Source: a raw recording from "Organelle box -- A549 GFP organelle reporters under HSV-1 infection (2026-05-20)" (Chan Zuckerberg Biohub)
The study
Live A549 human lung adenocarcinoma cells, each well carrying one GFP-tagged organelle marker, are left uninfected or given mCherry-tagged herpes simplex virus 1 (HSV-1) at MOI 3 and imaged on a spinning-disk confocal.

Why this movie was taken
It is one of 16 fields from infected well C2 with the MAP4 marker; 9 uninfected fields come from well D2. It was not chosen for what it shows, and fields of one well may overlap and are not independent replicates. Four panels show one field. Top left: GFP-MAP4 (microtubules), a maximum projection that may miss part of the cells' depth. Top right: label-free phase, one plane. Bottom left: the virus's mCherry, which fills infected cells, one plane. Bottom right: Hoechst (DNA), one plane. There are 8 frames, at 0, 3, 6, 9, 12, 15, 18 and 21 h after virus was added; 0.349 µm per pixel. Cells can move, divide or detach unseen between frames. Contrast is fixed, with gamma 0.7 for fluorescence; the brightest parts can saturate. Bleaching, drift and focus are not corrected.

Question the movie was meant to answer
Do the microtubule reporter, cell shape, nuclei and viral mCherry signal change over 21 h after virus is added, and if so when and in which cells?

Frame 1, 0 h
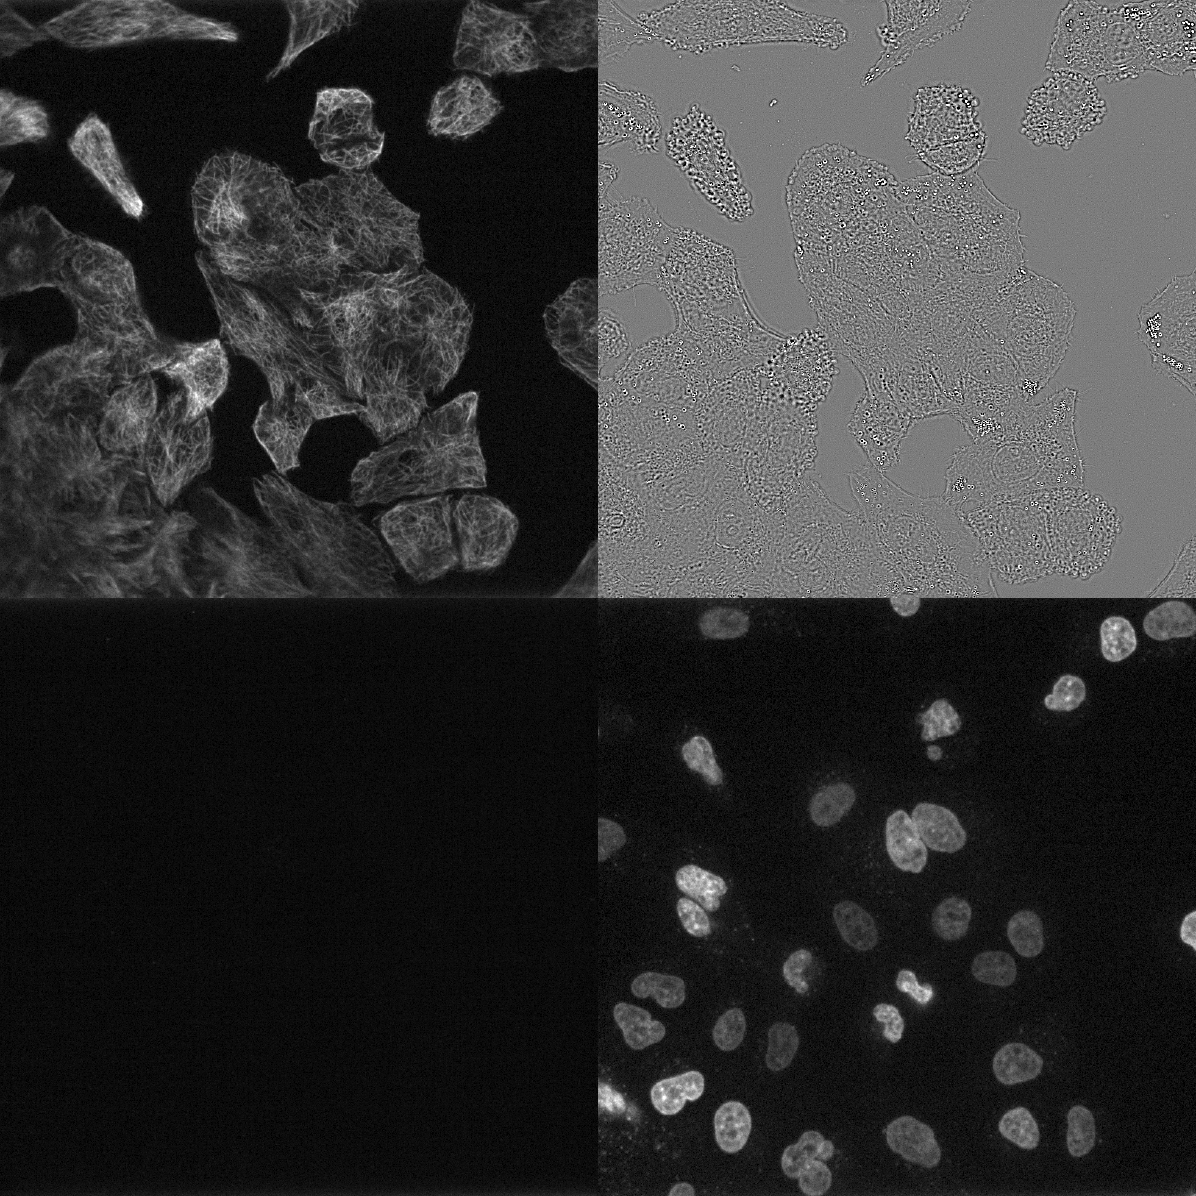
These A549 cells, a lung epithelial tumour line, are at their pre-expression baseline: virus has just been added, and no cell shows mCherry above background. That does not mean no virus has bound or entered, because mCherry fills a cell only once viral genes are being expressed.

MAP4 binds along microtubules and stabilises them, so GFP-MAP4 outlines the array that normally organises organelles and carries cargo. From other work, incoming HSV-1 capsids ride dynein along these tracks to nuclear pores and release their DNA into the nucleus, where viral transcription and replication follow. The experiment asks whether the array, cell shape and nuclei then change, and whether they do so in the cells that turn mCherry-positive.

At present, most cells lie spread in flat islands with long, curving filaments reaching their edges, and many nuclei are smooth ovals with mottled chromatin. The population is already mixed, however. Several compact cells have dense, bright MAP4 and granular cytoplasm; their brightness may partly reflect thickness, since the projection sums up depth less evenly in flat cells, or differing expression. Some nuclei are lobed or compact, and one has a small DNA body beside it. Such features seen later cannot be credited to infection by themselves.

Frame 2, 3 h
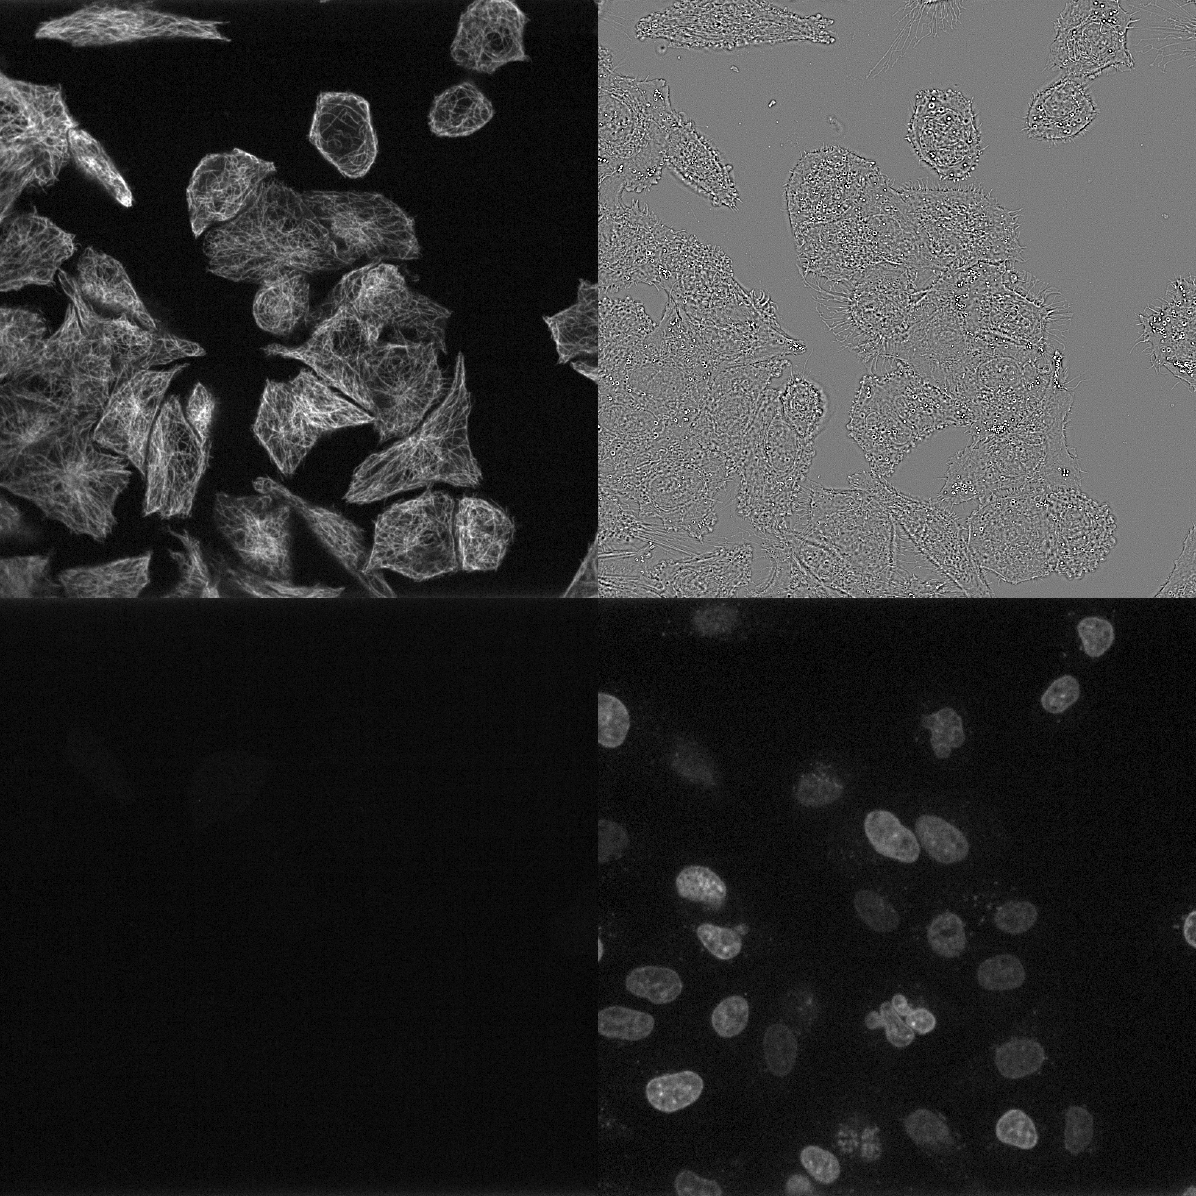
Viral gene expression is just starting: mCherry rises barely above background in three cells, the compact, MAP4-bright elongated cell seen at 0 h, a cell at the upper edge of the central island, and a cell cut by the field's right edge. In other work with an mCherry HSV-1, most cells switched on between about 1.7 and 5 h, spread over more than 3 h (PMC5671993).

The right-edge cell is already further on: its Hoechst, mottled at 0 h, now lies in a bright rim around a darker interior, as expected if a replication compartment is growing.

Shape change is more widespread than the reporter. Cells across the islands have pulled in their margins, opening gaps in MAP4 and leaving hair-like retraction fibres at many edges. One island cell is now small and round. Microtubules persist as long filaments; in one isolated compact cell they now run mainly along the rim. Sharper, brighter filaments may partly reflect better focus.

Uninfected fields keep their sheets joined over the same 3 h, whereas another infected field also opens up, so shared handling or imaging is an unlikely cause. Early infection below detection, viral entry, the inoculum or neighbour signals remain possible in the mCherry-negative cells that retract. One nucleus in the central island is strikingly multilobed, but lobed nuclei were present from the start.

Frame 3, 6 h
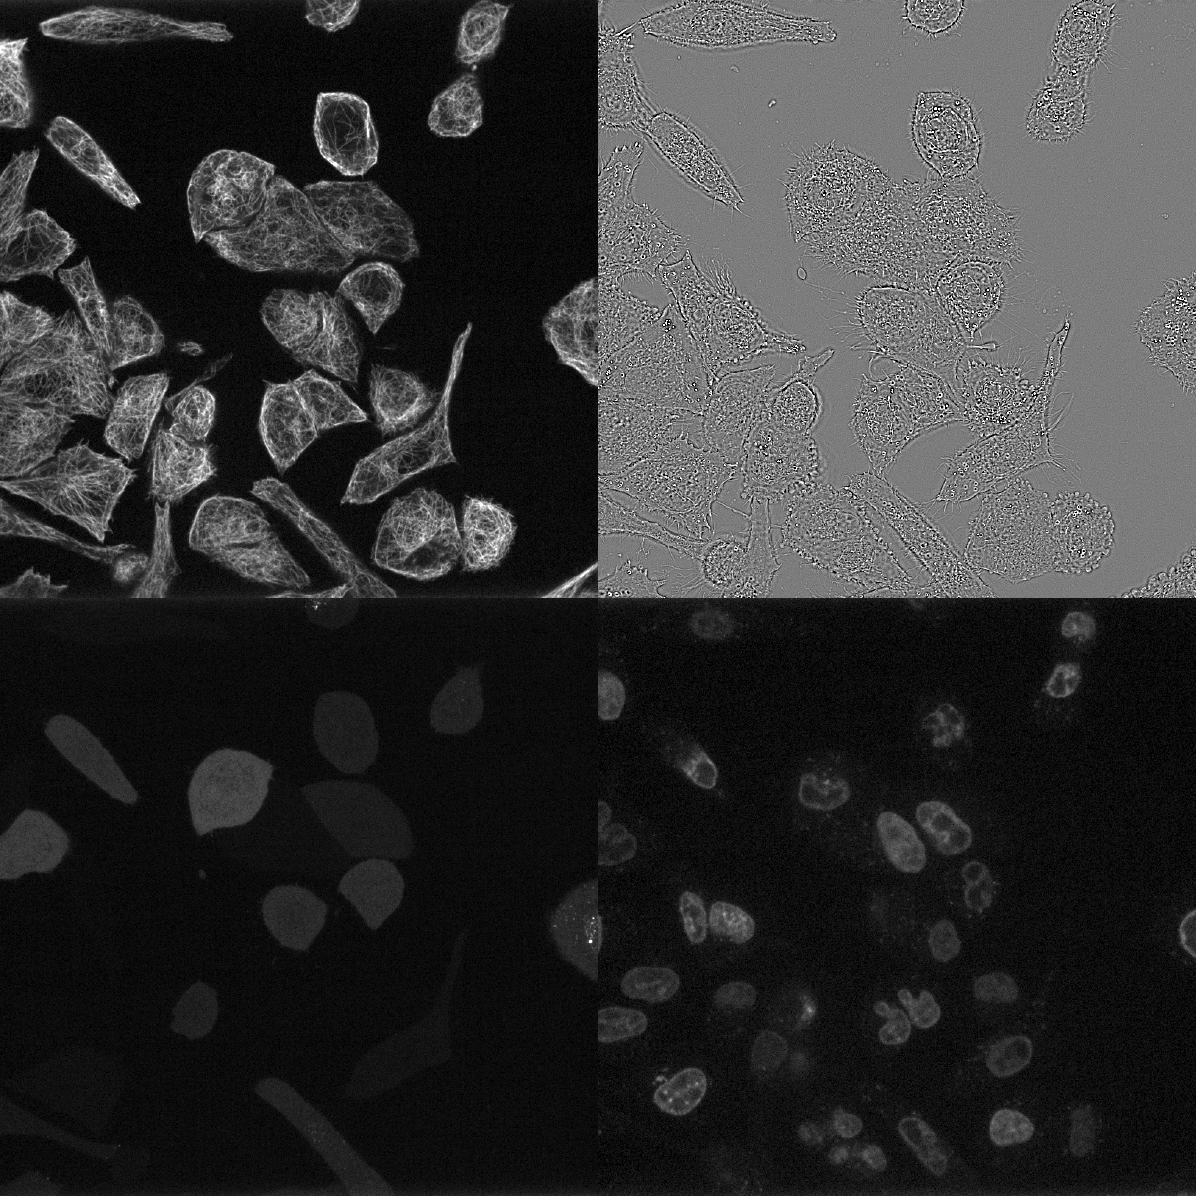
Infection has moved into strong viral gene expression: about a dozen cells now carry clear mCherry and some half-dozen more are faint. The cells that were faint at 3 h are all clearly positive, the one at the upper edge of the central island brightest, so that early signal was real. The spread in levels probably reflects different viral doses or start times.

Nuclei change in many of the same cells. Hoechst withdraws into rims or crescents around dark interiors, notably in the early cells and a rounded positive cell in the central island. In other work, HSV-1 replication compartments expand and push host chromatin outward from about this time (PMC6832731), the likely cause here; uninfected nuclei stay mottled without dark interiors.

Microtubules are rearranged, not lost. A weakly positive island cell replaces its central focus with an even mesh, while brighter cells have rim bundles and cleared patches. The isolated cell with rim microtubules at 3 h is now positive, with heavier rim bundles, so its rearrangement preceded clear mCherry. Retraction still includes mCherry-negative cells, so it does not track the reporter.

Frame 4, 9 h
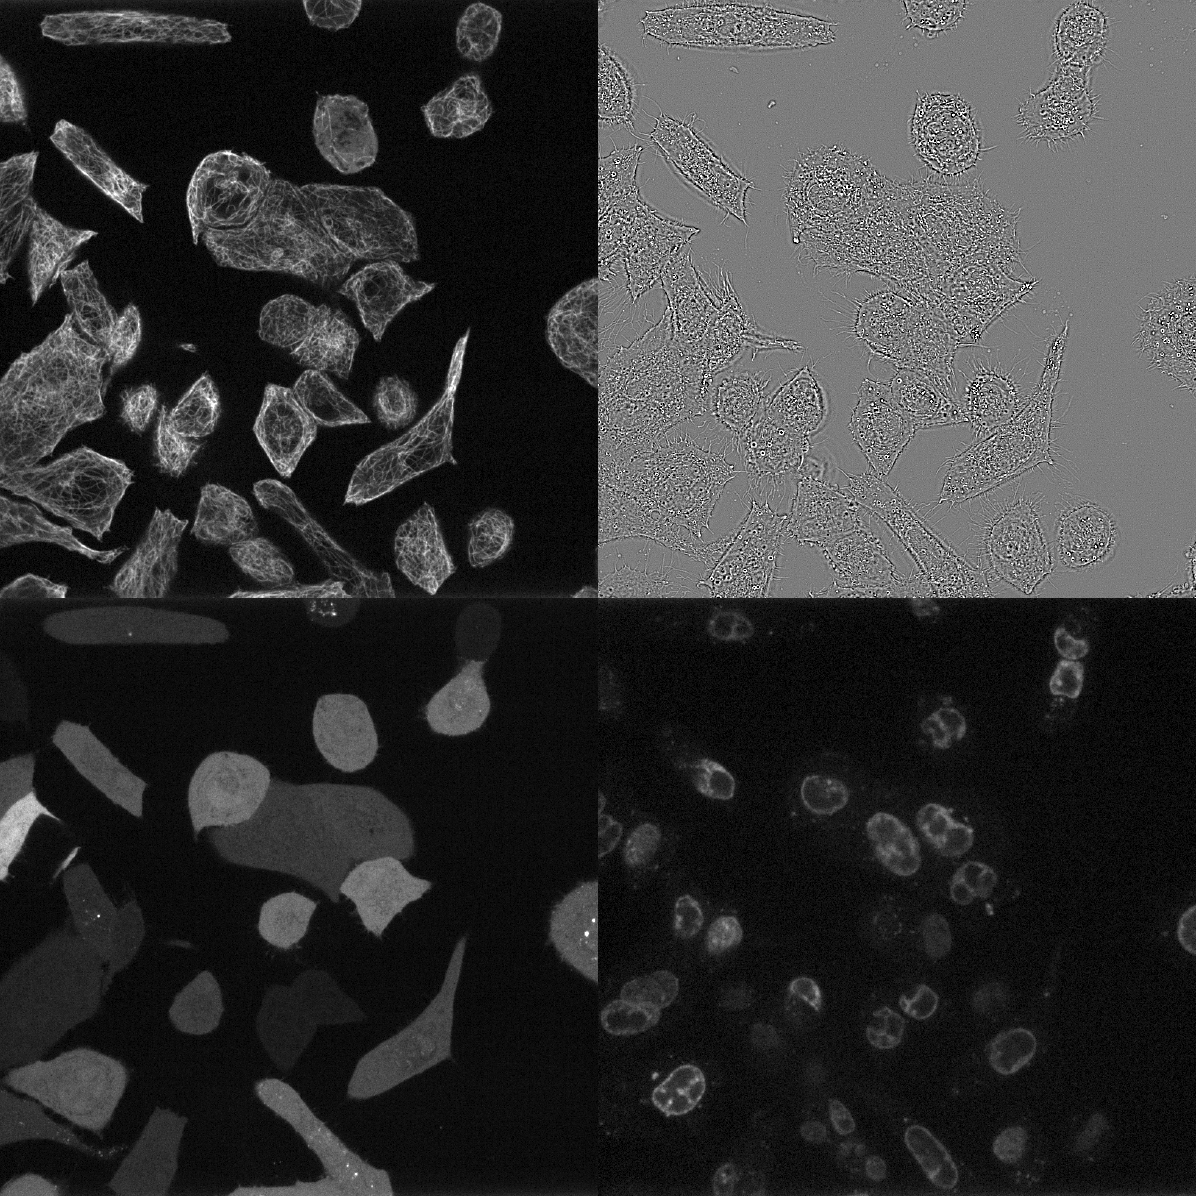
One infected cell abruptly loses its microtubule pattern. The isolated compact cell, which carried heavy MAP4 bundles round its rim at 6 h, now shows diffuse GFP-MAP4 throughout its cytoplasm with only a few filaments left, while its mCherry rises about fivefold. Either its microtubules have largely depolymerised or MAP4 has come off them; the reporter cannot tell which. In Vero cells the viral protein ICP0 dismantles the network, and a RING mutant of it bundles microtubules round the nucleus without dispersing them (PMC2882321), so bundling then dispersal is plausible here. One cell in another infected field makes the same switch in this interval. Most cells still keep filaments; a lower-left cell that had a radial array now has loops around its nucleus as mCherry rises.

Infection is now widespread: most cells carry mCherry, and those positive at 6 h have brightened steeply. In the central island, two neighbours that differed at 6 h now share nearly one mCherry level with no visible boundary, and their MAP4 networks run together around two nuclei. This suggests fusion, which HSV-1 glycoproteins can drive, though independent expression in overlapping cells could look similar.

Marginated chromatin spreads with the reporter: Hoechst forms rims or strands around dark interiors in both nuclei of the possible fusion, consistent with growing replication compartments. Several mCherry-negative cells shrink or round markedly, so contraction still does not track reporter level.

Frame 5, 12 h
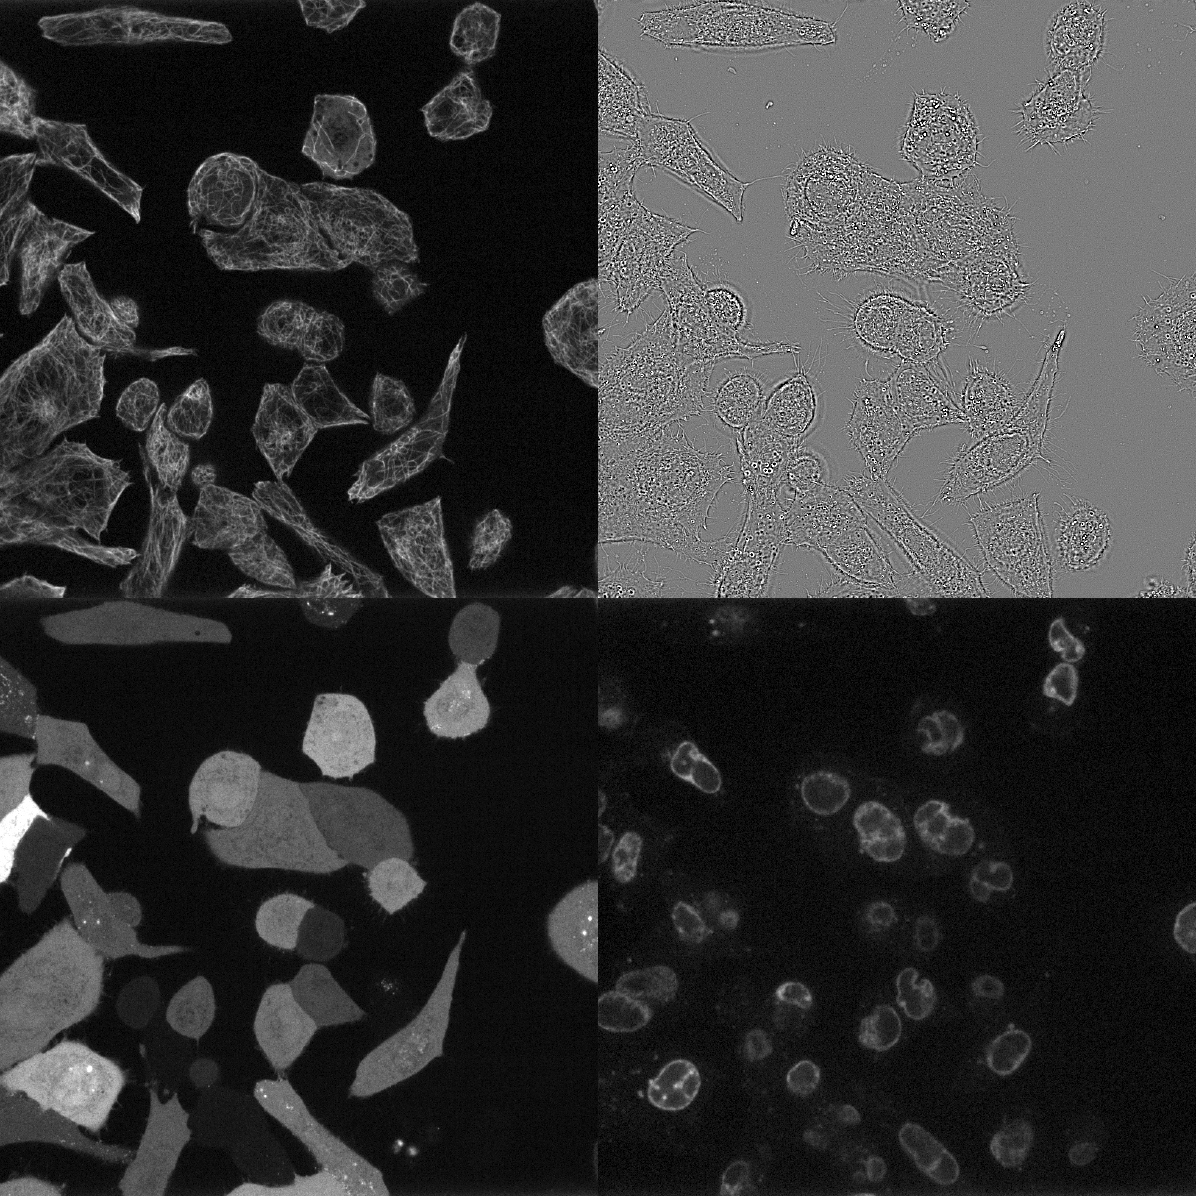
Viral expression keeps building, and the cells are keeping their cytoplasms separate. The two central-island neighbours that matched in mCherry at 9 h now differ across a sharp border, with a seam between their MAP4 arrays. Freely diffusing mCherry should even out in a shared cytoplasm, so the fusion suggested at 9 h now looks unlikely; they probably just had similar levels. Similar sharp steps separate pairs below the island, as expected if each cell runs its own infection clock.

Late starters are catching up, and the large left cell, which holds two touching nuclei, has brightened strongly. Hoechst rims around dark interiors persist or sharpen in many positive nuclei, consistent with advanced replication compartments.

The early bright cell at the island's lower right has shrunk to a small, spiky body with a reduced MAP4 array, and the isolated cell's MAP4 stays mostly diffuse with a few thick filaments, whereas most positive cells keep a filament network. Near the lower right, a cell without cytoplasmic mCherry has spread out again, by roughly a third in area, so contraction there was reversible. It now holds a few bright mCherry puncta, so it has met viral protein even though it is not visibly making it.

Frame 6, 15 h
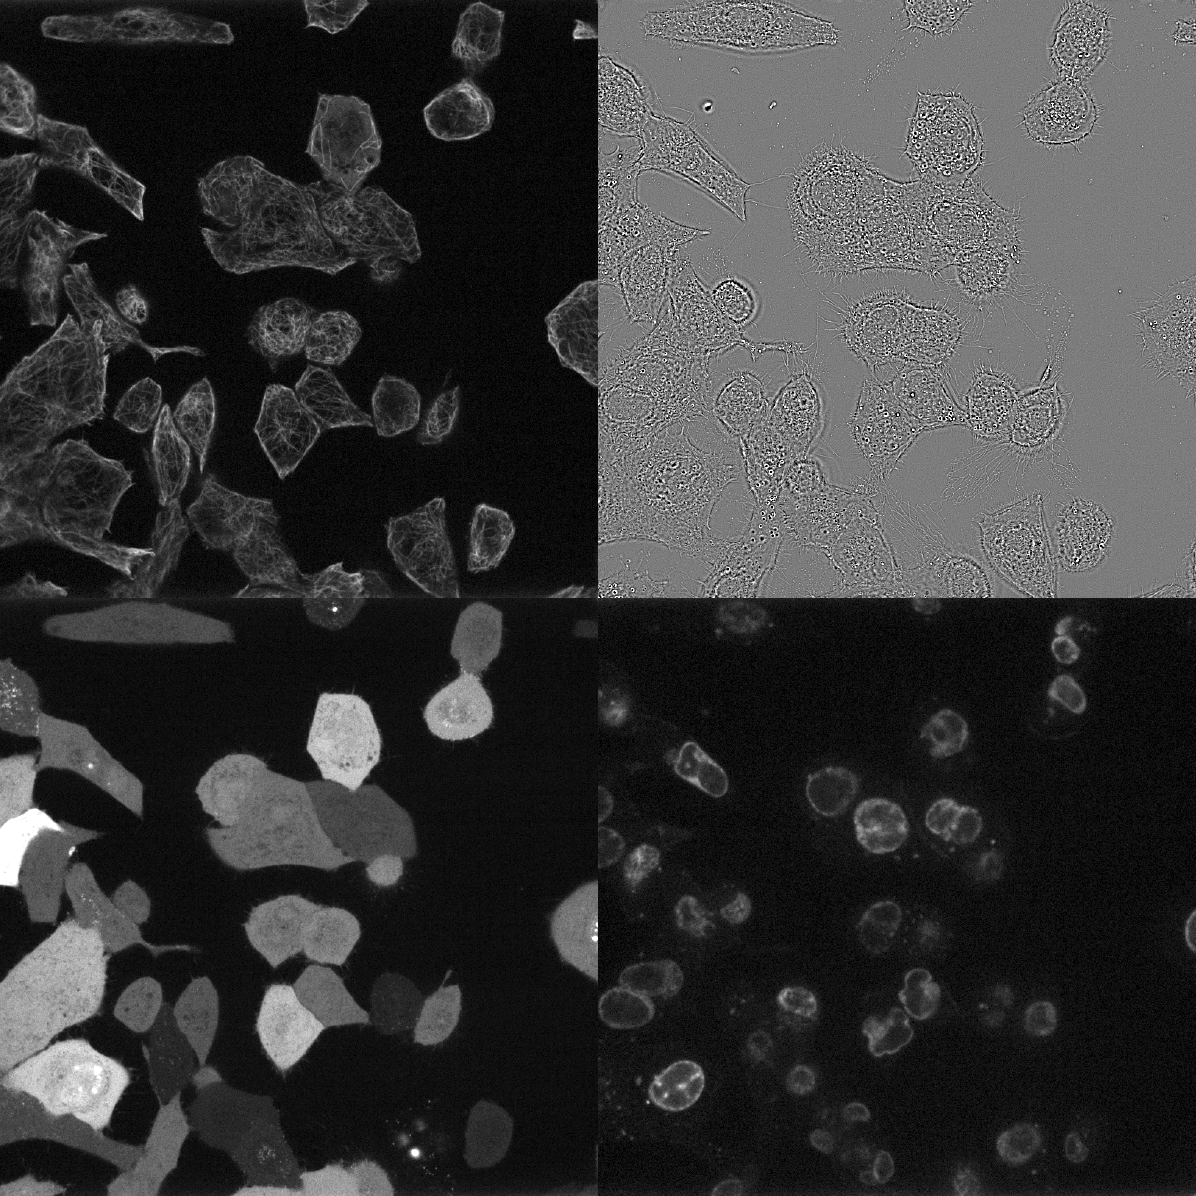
Late-infected cells are now contracting while the last starters switch on. The long, mCherry-positive spindle cell at lower right has pulled into a compact body beside its neighbour, leaving fine retraction fibres along its former track, and a positive elongated cell at the bottom has shortened in the same way. Weakening adhesion with continued contractility is the probable cause. The island's small spiky cell has shrunk further, leaving only a remnant of MAP4, whereas most others keep filament networks.

Several near-negative cells at lower left and lower right are now positive, so almost every cell expresses viral genes. The lower-right cell with mCherry puncta still has no cytoplasmic fill, yet its Hoechst now forms a rim, so it is probably infected.

The pair below the island, sharply different at 12 h, now matches: the dim cell rose about fivefold while its partner stayed level. A shared cytoplasm should have pulled the brighter cell down, so independent expression is the better explanation, and separate MAP4 arrays and a faint seam agree. The island's rounded cell has flattened and its border with its neighbour has blurred, which thinning or overlap could explain. The other sharp island border persists.

